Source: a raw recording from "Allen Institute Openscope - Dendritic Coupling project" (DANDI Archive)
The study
The authors image calcium in apical dendrites and cell bodies of pyramidal neurons in mouse visual cortex, to ask whether their coupling depends on how well visual input matches predictions. Mice were habituated to Gabor-patch sequences and natural movies, whose patterns were violated in later sessions.

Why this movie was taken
It is one of many recordings, here with movies in their habitual forward direction; it was not chosen for what it shows. Awake head-fixed female mouse 655042 (Cux2-CreERT2;Camk2a-tTA;Ai93, 94 days old), free to run on a wheel; lateromedial visual area. Layer 2/3 pyramidal neurons express GCaMP6f (brighter when calcium rises). Two planes filmed together by two-photon: left, nominal 8 µm, aimed at apical dendrites (may include upper somata); right, nominal 100 µm. Bright cells can ghost between panels. Movies: 'Touch of Evil' 0.8-9.8 s, 'flower' 10.8-19.8 and 30.8-39.8 s, 'worms' 20.8-29.8 and 40.8-49.8 s; 1 s blanks between. Mean running speed per 2.5 s ranges from 11 to 60 cm/s, lowest at 17.5-20 s. Excerpt of 50.12 s, 160 frames, each averaging three raw frames (9.5 Hz); motion-corrected and denoised; contrast fixed separately per panel, gamma 0.7. Scale not recorded; orientation may be rotated or mirrored.

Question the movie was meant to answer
Does calcium signal in either plane change during the clip, where, and does any change relate to the movies, the blanks or running?

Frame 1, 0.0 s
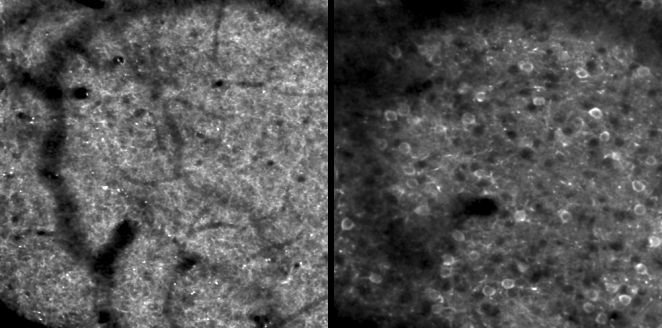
Layer 2/3 pyramidal neurons in this visual area receive input from the eyes, relayed through thalamus and primary visual cortex, mostly on their basal and proximal dendrites, while their apical tufts near the pia collect much of the feedback and modulatory input. Spikes open voltage-gated calcium channels, and GCaMP6f reports the calcium that enters; dendrites can also raise calcium locally through NMDA receptors and their own channels. Filming both planes asks whether tuft and soma signals move together as familiar movies play and the mouse runs.

The shallow plane is a dense felt of fine dendrites and probably axons, with scattered bright points and few obvious somata, crossed by blood vessels that lack the indicator. In the deep plane many somata appear as rings because GCaMP6f is largely kept out of the nucleus. Dark round gaps are probably unlabelled cells or small vessels, and the large dark oval is probably a vessel; the dim tissue beside it may lie in the shadow of surface vessels.

The first movie starts at 0.8 s, so the cortex is still in the pre-movie period. Somata differ in brightness, but one frame cannot separate calcium from expression level or focus, so this serves as the reference for later changes.

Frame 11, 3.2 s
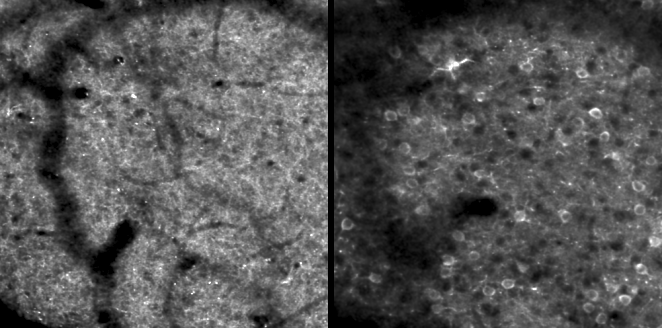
Individual layer 2/3 neurons fire at different moments while most of their neighbours stay quiet. In the shallow plane, scattered points that were bright in the opening blank fade by about 1 s, probably as brief dendritic or axonal activity ends. In the deep plane, one soma within the dim tissue near the field's edge is slightly brighter at 0.9 s, bright at 1.3-1.6 s and mostly back to its starting level by 2.2 s, as expected when a brief spike burst ends and calcium is cleared. A short process elsewhere in the deep plane is bright at 2.2-2.5 s, with no obvious soma attached. By 3.2 s, a second neuron lights up together with several processes radiating from it. This is probably a burst of spikes whose calcium entry extends into proximal dendrites as the spikes backpropagate.

Also at 3.2 s, small bright spots appear in two places in the shallow plane, probably local dendritic or axonal calcium. They rise with the active neuron, but neither lies directly over it, so they are not its ghost and nothing yet shows that they are its tuft. The first response follows movie onset, but a single event during running cannot separate visual drive from locomotion or spontaneous firing.

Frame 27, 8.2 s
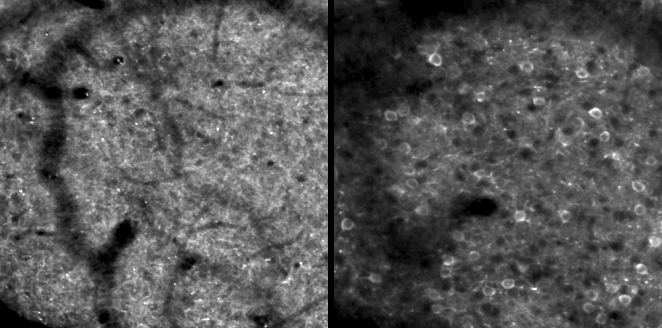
The neuron that fired at 3.2 s falls silent, and its near neighbour fires a few seconds later, so activity in the deep plane stays sparse. In the first cell, calcium falls together in the cell body and the processes around it, much weaker at 4.1 s, faint at 4.7 s and gone by 5.7 s. That fits the end of a burst followed by calcium extrusion and release from GCaMP6f. A blurred patch inside the dim tissue brightens from about 3.5 s, peaks near 5.0 s and fades by 6.6 s, probably an active soma out of focus. A small structure at the field's edge is briefly bright near 6.3 s. The neighbour is a faint ring through 7.3 s, then bright at 8.2 s with its nucleus still dark, so this is probably fresh spiking in a separate cell.

In the shallow plane, the bright spots of 3.2 s have faded by 8.2 s, with no tuft-wide rise accompanying the new somatic event.

These cells respond mid-movie, so particular scenes could drive them, but running and spontaneous firing remain possible.

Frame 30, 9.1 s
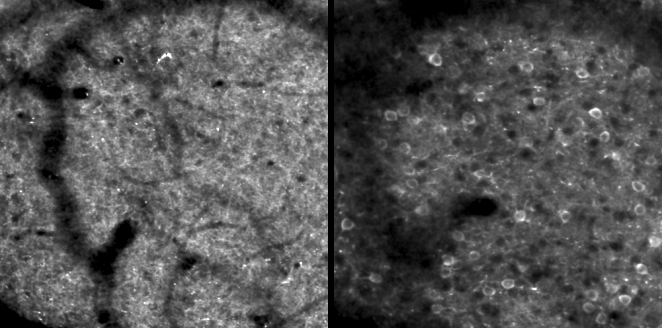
The soma that began firing at 8.2 s reaches the peak of its brief burst, and a separate stretch of dendrite in the shallow plane then becomes active. The soma, a near neighbour of the 3.2 s cell beside the dim tissue, goes from a modest ring at 8.2 s to very bright at 8.5 s and is dimmer at 8.8 s. By 9.1 s it is back to about its 8.2 s level, still well above rest. That fits a short burst of spikes, after which calcium clears and GCaMP6f releases it. Its neighbours hardly change.

In the shallow plane, a short arched process appears at 8.8 s and is brighter at 9.1 s, while the felt around it stays unchanged. It does not lie over that soma and rises as the soma falls, so it is neither an obvious ghost nor clearly its tuft. It is probably a local dendritic event, or a branch driven by a neuron outside the plane.

'Touch of Evil' is still playing, so the blank cannot explain either event; scene content, running and spontaneous activity remain possible.

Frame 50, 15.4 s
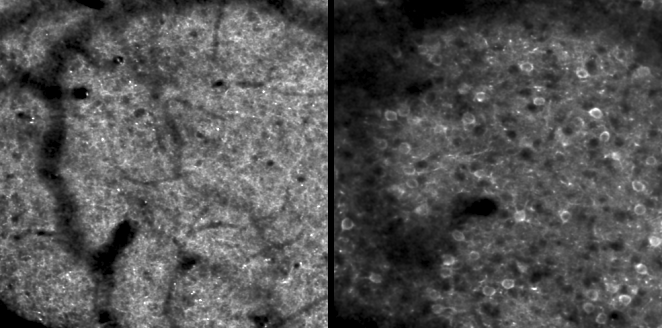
Calcium drops back in the arched process and the 8.5 s soma, and a few different neurons take their turn around the movie change. In the shallow plane the arch is reduced to faint points at 10.1 s and gone by 11.3 s, as expected after a brief event. The soma rises again slightly at 9.8 s, probably with a few more spikes, then is much dimmer by 10.1-10.4 s.

As 'Touch of Evil' ends and the screen goes blank, three deep structures brighten one after another: a small spot near the tissue edge, a star-shaped cell with short processes that peaks near 10.7 s, and a soma in a cluster of others that peaks near 11.0 s. All have largely faded by 12.3 s. A cell cut off by the field's edge is already brightening before 'flower' begins, is bright at 11.3-12.3 s, then fades. A last soma beside the dim tissue flares briefly at 12.6-13.2 s. The short sequence could be a response to the movie ending, but most somata ignore the change, so it is not a general offset or onset response.

From about 13.2 s to 15.4 s both planes are mostly quiet.

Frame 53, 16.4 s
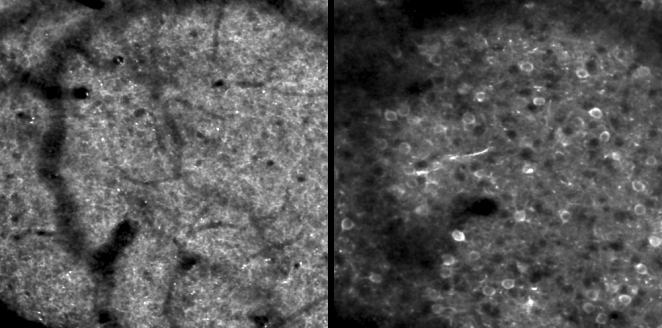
Several separate layer 2/3 structures become active almost together, ending the quiet spell partway through 'flower'. A long, gently sloping dendrite, faintly visible at rest, starts to brighten at 16.1 s and is bright along two roughly aligned stretches by 16.4 s. These could be one dendrite dipping out of the plane or two neighbouring branches. Calcium rising along such a length probably reflects spikes backpropagating from a soma not identified here, though a regenerative dendritic event is possible.

By 16.4 s, a soma beside the dim region next to the oval vessel has jumped from a faint ring to very bright. It had been silent until now and is a different cell from those that fired at 1.6 and 8.5 s. A small cell or process that began brightening at 16.1 s is also bright. So is the star-shaped cell that fired near 10.7 s, so one neuron can join more than one episode. Most somata are unchanged.

The shallow plane shows no matching rise. Near-coincidence suggests shared input, perhaps from the scene; running also begins to slow in this 2.5 s period, so a change of state is possible.

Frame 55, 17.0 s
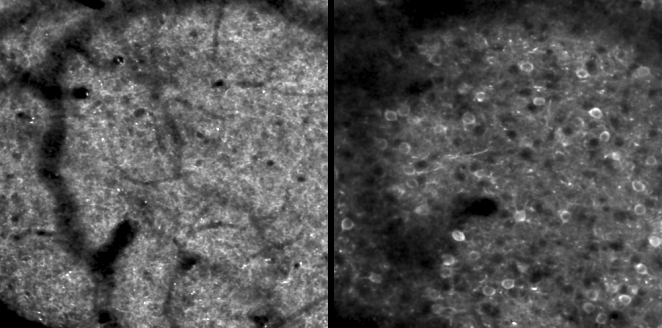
The near-coincident burst breaks up because each structure follows its own calcium time course. Both aligned stretches of dendrite lose more than half of their signal by 16.7 s and are down to thin, faint lines by 17.0 s. Falling in step fits one dendrite or a shared drive, and the speed fits a brief event: thin processes have much membrane for their volume, so pumps clear calcium quickly. The soma beside the dim region instead keeps rising, peaks at 16.7 s and is clearly dimmer at 17.0 s, so it probably fired for slightly longer. This lag gives no sign that it drives the dendrite, although slower somatic calcium could also produce it.

The star-shaped cell and the small cell or process dim together, each down to roughly half at 16.7 s and near rest by 17.0-17.3 s, as after short bursts. The shallow plane shows no matching change beyond a possible faint ghost of the bright soma, so tuft involvement remains unsupported. 'Flower' continues throughout, so the scene alone cannot be credited yet.

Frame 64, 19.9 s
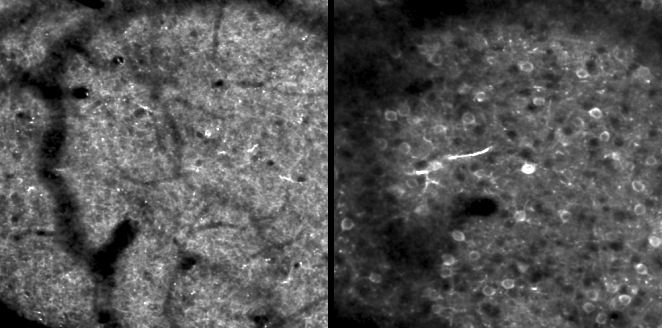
The strongest coordinated activity so far begins late in 'flower', now with both planes involved. The two aligned dendritic stretches rise slightly at 18.0 s, sag by 18.6 s, then are intensely bright at 19.5 and 19.9 s. A branching process beneath them and a blurred, soma-sized patch between them brighten too. This third joint rise favours one neuron, perhaps with its cell body slightly out of focus, probably firing a stronger burst that backpropagates through its branches. The small cell active at 16.4 s proves to be part of a soma whose calcium stays moderately raised from 18.0 s, then climbs steeply at 19.5-19.9 s. A soma at the far edge of the field flares alone at 18.0 s.

Several separate short processes light up across the shallow plane by 19.5 s, more by 19.9 s. Their shapes do not copy the deep structures, so ghosting is unlikely; they could be tuft branches of these cells, but no connection is visible.

The rise precedes the blank at 19.8 s and falls in the slowest running bin, so neither the blank nor fast running explains it; scene content or the change of state remains possible.

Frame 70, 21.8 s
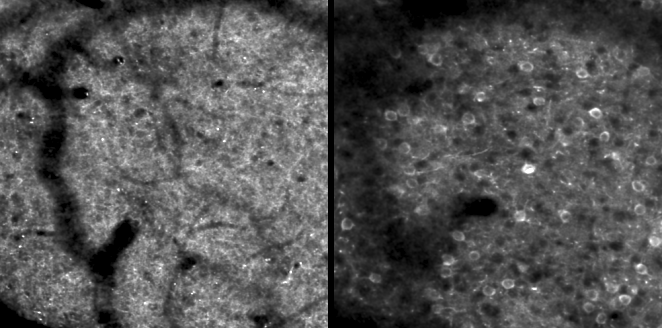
The neuron behind the bright dendrites stops its strong firing as the blank begins, and its calcium clears over about a second. The two aligned stretches, the branching process and the soma-sized patch weaken together from 20.2 s and are faint by 21.1-21.4 s, which further favours one cell. The shallow processes peak with them at 19.9 s and fall somewhat faster: they keep about two-thirds of their signal at 20.2 s, about a third at 20.5 s, and most are near rest by 21.1 s. Thinner branches clear calcium faster, or their events were briefer. This shared rise and fall makes a tuft of the same cell conceivable, but separate neurons with shared input would look alike. One shallow process outlasts the rest and is still visible at 21.8 s.

A different soma stays very bright throughout, dips slightly near 20.8 s, recovers at 21.1-21.4 s and then dims. Such persistence probably needs repeated spiking. The soma beside the dim region brightens at 20.8 s, too early to credit 'worms', and relaxes by 21.4 s.

'Worms' brings no population-wide response. The dendrites' decline fits loss of visual drive, but a self-ending burst would look the same.

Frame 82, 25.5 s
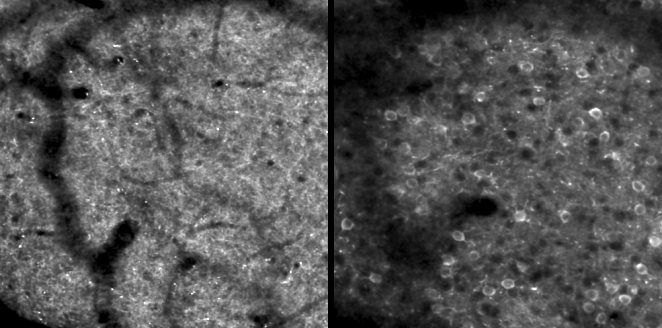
The layer 2/3 network settles into a quiet stretch partway through 'worms', as the last activity from late 'flower' dies away. The persistently bright soma drops to a small bright remnant by 22.4-22.7 s and is almost at rest by 23.0 s, so its repeated spiking has probably stopped and calcium extrusion has caught up. At rest it is almost invisible, so low resting fluorescence does not rule out a strongly responsive neuron. The soma that fired at 8.5 s gives a small, brief rise near 22.1 s.

The lingering shallow process, at about half of its peak at 21.8 s, is down to about a fifth by 22.7 s and merges with the felt over the next two seconds. It therefore decays alongside that soma rather than outliving it, as expected when prolonged activity stops. A small spot in the deep plane appears near 23.0 s, while most somata hold steady.

New shallow points and short streaks at 25.5 s may be local calcium events, but vessel outlines change in both planes then, suggesting axial brain motion. Neither movie content nor running can be credited with them yet.

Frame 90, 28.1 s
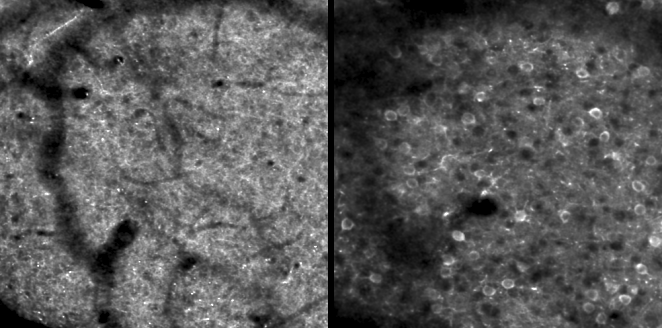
Several layer 2/3 neurons break the quiet with brief, near-coincident firing in mid-'worms'. The soma beside the dim region brightens at 25.8 s, is intensely bright from 26.5 to 27.1 s and falls close to its starting level by 28.1 s, its largest response yet, probably a longer spike train. A soma near the tissue edge flares at 26.5-26.8 s and is gone by 27.7 s. Another soma and the aligned dendrites are bright at 26.5 s, then much weaker by 26.8 s. As at 16.4 s, the dendrites fade before the soma beside the dim region. Their recurrence under a different movie suggests shared drive not tied to one scene, such as arousal.

By 27.7-28.1 s a curved process and patches beside the vessel become active in the deep plane, and a long, beaded dendrite or axon lights up in the shallow plane. That process has no deep counterpart, unlike the patch inside the shallow vessel at 26.5-27.1 s, which matches the bright soma's position and is its ghost. The same 'worms' scenes return at 46-48 s.

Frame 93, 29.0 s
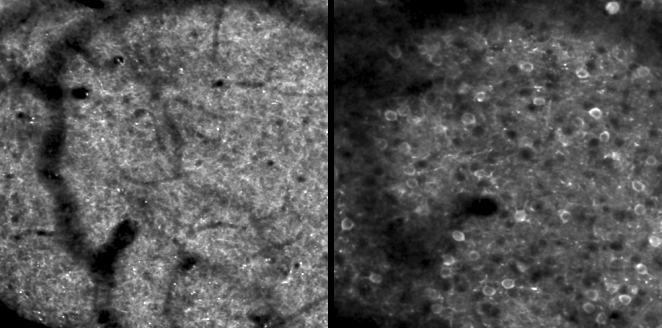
The processes that lit up together at 28.1 s have already finished their event, and calcium drops at both depths while 'worms' still plays. In the deep plane, the curved process and the patches on either side of the vessel are clearly weaker at 28.4 s and mostly gone by 28.7 s. In the shallow plane the long, beaded process is faint at 28.4 s and lost in the felt by 28.7 s. Such quick, shared decay fits brief spiking followed by rapid clearance from thin processes. The close timing makes a tuft branch of a deep cell conceivable, but separate neurons sharing an input would look the same, and no connection is visible.

One soma at the far edge of the deep field brightens at 28.4 s and stays bright through 29.0 s, probably from continued spiking. Most other somata hold steady. The blank begins only at 29.8 s, so loss of the movie cannot explain the decline.

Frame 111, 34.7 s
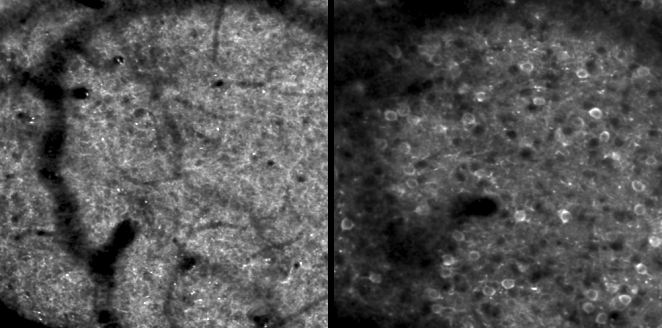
Layer 2/3 begins to replay the sequence seen 30 s earlier, with the same structures firing in the same order. The far-edge soma is dim by 29.9 s, when a loose cluster of shallow points brightens just into the blank and fades by 30.9 s; several are the points that were bright in the opening blank. The soma inside the dim tissue that fired at 1.3-1.6 s rises again just after movie onset, is intensely bright at 31.5-31.8 s and fades to a faint ring by 32.8-33.1 s. The neuron that lit up with its processes at 3.2-3.5 s does so again at 33.1-33.7 s, and calcium clears by 34.7 s. The blurred patch in the dim tissue follows, peaking near 35.0 s as it did at 5.0 s.

A shallow spot brightens together with the branching neuron on both occasions. It is offset from the cell body, so it is no ghost; it could be that cell's tuft or an axon sharing its input.

Sub-second repetition of such an order is hard to ascribe to spontaneous firing. It suggests locking to the stimulus, yet the listed movies differ ('Touch of Evil', then 'flower'), and 'flower' does not reproduce its first showing. The listed order may not fit, or drive may not depend on scene identity.

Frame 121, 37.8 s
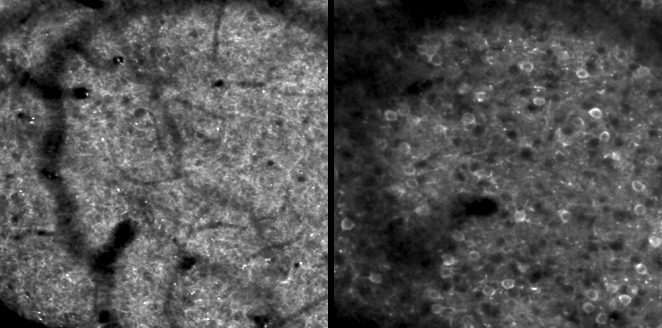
Layer 2/3 falls mostly quiet through the middle of the second 'flower', just as it did in the middle of 'Touch of Evil' 30 s before. One soma, briefly bright at 34.4-34.7 s, is back to a faint ring by about 35.3 s, as expected when spiking stops and calcium is cleared. The blurred patch in the dim tissue fades from its peak near 35.0 s. A small structure at the field's edge is bright at 35.6-36.3 s and gone by 36.9 s. The same structure was briefly bright near 6.3 s, so the earlier order continues to repeat, though it is brighter now.

At 36.3 and 36.9 s, the aligned dendrites remain thin, faint lines and the soma beside the dim region does not flare. The 16.4 s burst therefore does not return at the matching point of the movie listed as the same. Either these cells respond unreliably to that scene, or the listed identity does not describe what drives them; the faithful return of the 'Touch of Evil' cells makes simple unreliability a weaker explanation.

In the shallow plane a few points brighten around 35.6-36.6 s, with no extended dendritic event.

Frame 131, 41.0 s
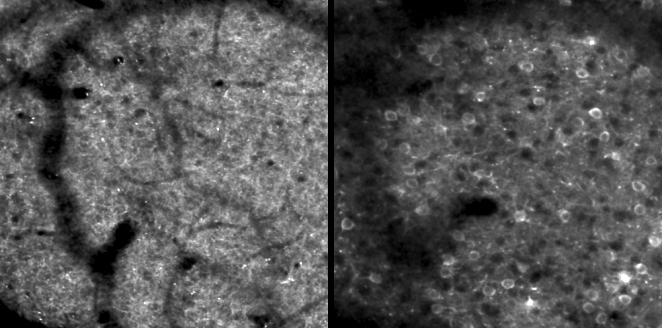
Layer 2/3 keeps repeating its earlier sequence, now the part that spanned the end of the first movie. The soma beside the dim tissue that peaked at 8.5 s does so again at 38.5 s, with a small second rise near 39.4-39.7 s as at 9.8 s. The shallow arched process of 9.1 s lights up again at 38.8-39.4 s, once more one or two frames after that soma. A fixed delay repeated in two showings suggests that both belong to one driven sequence, though not that they are one cell.

Across the blank, the small spot near the tissue edge rises from 39.7 s, the star-shaped cell from 40.0-40.3 s, and the clustered soma flickers near 39.7-40.0 s and is very bright at 41.0 s. These three took their turns at 9.8-11.0 s. No such group fired at the other two blanks, so this is not a general offset response.

The aligned dendrites stay thin and faint at 39.4 s, so the strong late-'flower' burst does not return with the movie listed as the same. In mouse V1, repeated natural movies evoke sparse episodes that keep their timing while their strength varies (PMC8397750), and the precision here resembles that.

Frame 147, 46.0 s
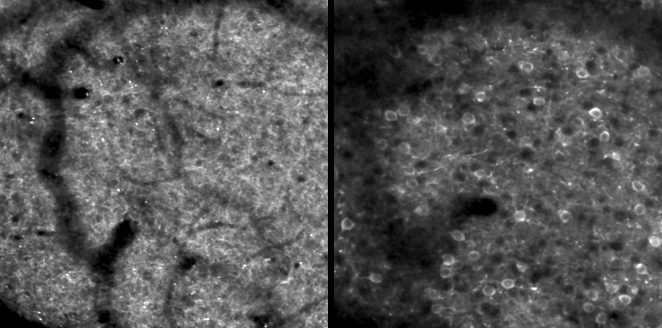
Layer 2/3 drops back to sparse activity as the second 'worms' showing continues, still following the pattern of 30 s earlier. The very bright soma, the star-shaped cell with its short processes and the small tissue-edge spot have all lost most of their signal by 41.9 s, as expected when brief bursts end and calcium is cleared. The cell cut off by the field's edge then peaks at 41.9 s and no longer stands out by about 42.6-42.9 s, as it did at 11.7 s during the first 'flower'. Most somata then hold steady through 45.1 s, matching the quiet of 13.2-15.4 s. In the first 'worms' showing, by contrast, this edge cell was silent at the corresponding time.

In the shallow plane a short bright process lies over the position of the active soma, but it is equally visible before and after the soma fires, so it reports resting fluorescence rather than a calcium event.

By 46.0 s a small spot appears on the soma that stayed bright around 20-22 s, the aligned dendrites look slightly clearer, and the soma beside the dim region shows a modest ring. These are among the cells that fired at 16.4 and 26.5 s, but these rises are still weak.

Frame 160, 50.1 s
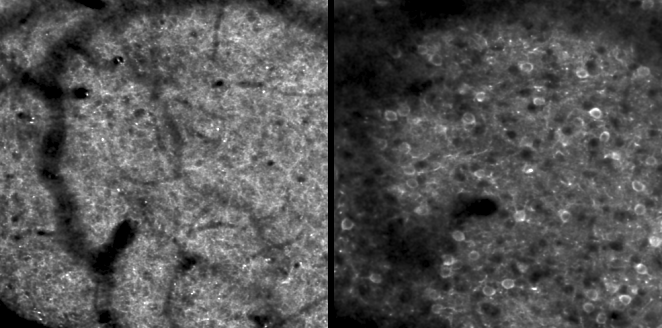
A familiar group of layer 2/3 structures fires together again, at nearly the same delay into the movie as at 16.4 and 26.5 s. The aligned dendrites, the soma that stayed bright around 20-22 s and the star-shaped cell brighten at 46.3 s; the soma beside the dim region and the tissue-edge soma peak at 46.7 s. By 47.0-47.3 s the dendrites have faded while the soma is still dimming, repeating the earlier lag. The star-shaped cell took part at 16.4 s but not 26.5 s, and the tissue-edge soma at 26.5 s but not 16.4 s. So the link is not specific to 'worms': the first 'flower', 30 s earlier, matches at least as well. All three flares also fall in 2.5 s periods when running drops below the preceding period, so a change of state could contribute.

The processes beside the vessel active at 27.7-28.1 s do not return. At 48.9-49.5 s the dendrites brighten again with the soma beside the dim region, and the persistent soma peaks at 49.8 s. This is a weaker version of the 19.5-19.9 s burst, and this time the shallow processes stay silent, so the coupling between depths may depend on burst strength. By 50.1 s the dendrites are faint.

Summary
Layer 2/3 pyramidal neurons combine visual input on their lower dendrites with feedback onto apical tufts. GCaMP6f reports calcium entering with spikes or through local dendritic channels. Here most somata held steady while a few took turns firing, usually for about a second, and calcium then cleared.

During 'Touch of Evil', different neurons fired at 1.6, 3.2 and 8.5 s, the 3.2 s cell with its surrounding processes, and a shallow arched process followed at 9.1 s. A few cells fired around the first blank. The first 'flower' brought a near-coincident burst at 16.4 s, then strong activity in aligned deep dendrites with several shallow processes at 19.5-19.9 s. In the first 'worms', somata and the aligned dendrites flared near 26.5 s, and processes at both depths lit briefly at 28.1 s. From about 30 s the activity of the first 20 s returned, with the same structures in the same order about 30 s later: the early cells at 31.5, 33.4 and 38.5 s, the blank cells at 40-41 s, the joint flare at 46.3-46.7 s and a weak echo of the late burst at 49-50 s.

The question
Calcium clearly changes in both planes, in scattered somata and deep processes and in isolated shallow processes. The main pattern is repetition: 12 of 14 sizeable deep events from the first 20 s recurred about 30.0-30.3 s later, as did several shallow ones, against none at a 15 s lag. Thirty seconds is exactly three movie-plus-blank cycles, so activity is probably locked to the stimulus schedule. It does not follow the listed movies, however: the second 'flower' repeated none of the first one's sizeable events, and 'worms' shared mainly the flare 5.5-6 s after onset, which the first 'flower' also had. The listed order may not match what was shown, or drive may not depend on scene identity; the clip cannot tell. No blank or movie change brought a population-wide response. Running is not excluded, because its speed profile also nearly repeated after 30 s, and the joint flares fell as it slowed. Speeds averaged over 2.5 s cannot by themselves explain timing repeated to a third of a second. Shallow and deep signals cannot be assigned to the same neuron.

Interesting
1. The order of firing returned after 30 s with sub-second precision although the listed movies differed. That it repeats is nearly certain; its cause is not. In mouse V1, repeated movies evoke sparse episodes that keep their timing while their strength varies (PMC8397750). Checking the presentation log, then repeating each movie many times in shuffled order while tracking pupil and running, would separate scene, order and state.

2. The depths were coupled selectively. A shallow spot fired with the branching neuron at 3.5 and 33.4 s, and the arched process followed one soma at 9.1 and 39.1 s. Many shallow processes joined the strongest dendritic burst at 19.9 s but not its weaker echo at 49.2 s. In layer 5 cells, smaller somatic events often fail to reach the tuft (PMC6974354); a similar threshold here is a guess, and shared input is the alternative. Tracing single sparsely labelled cells through both planes would decide.

3. The aligned dendrites peaked and faded before the soma beside the dim region at 16.4-17.0, 26.5-26.8 and 46.3-47.3 s. Faster clearance from thin branches, or different cells with different spike trains, could explain it. The lag is fairly certain, its cause is not. Tracing the dendrite to its soma and imaging both faster would separate these.

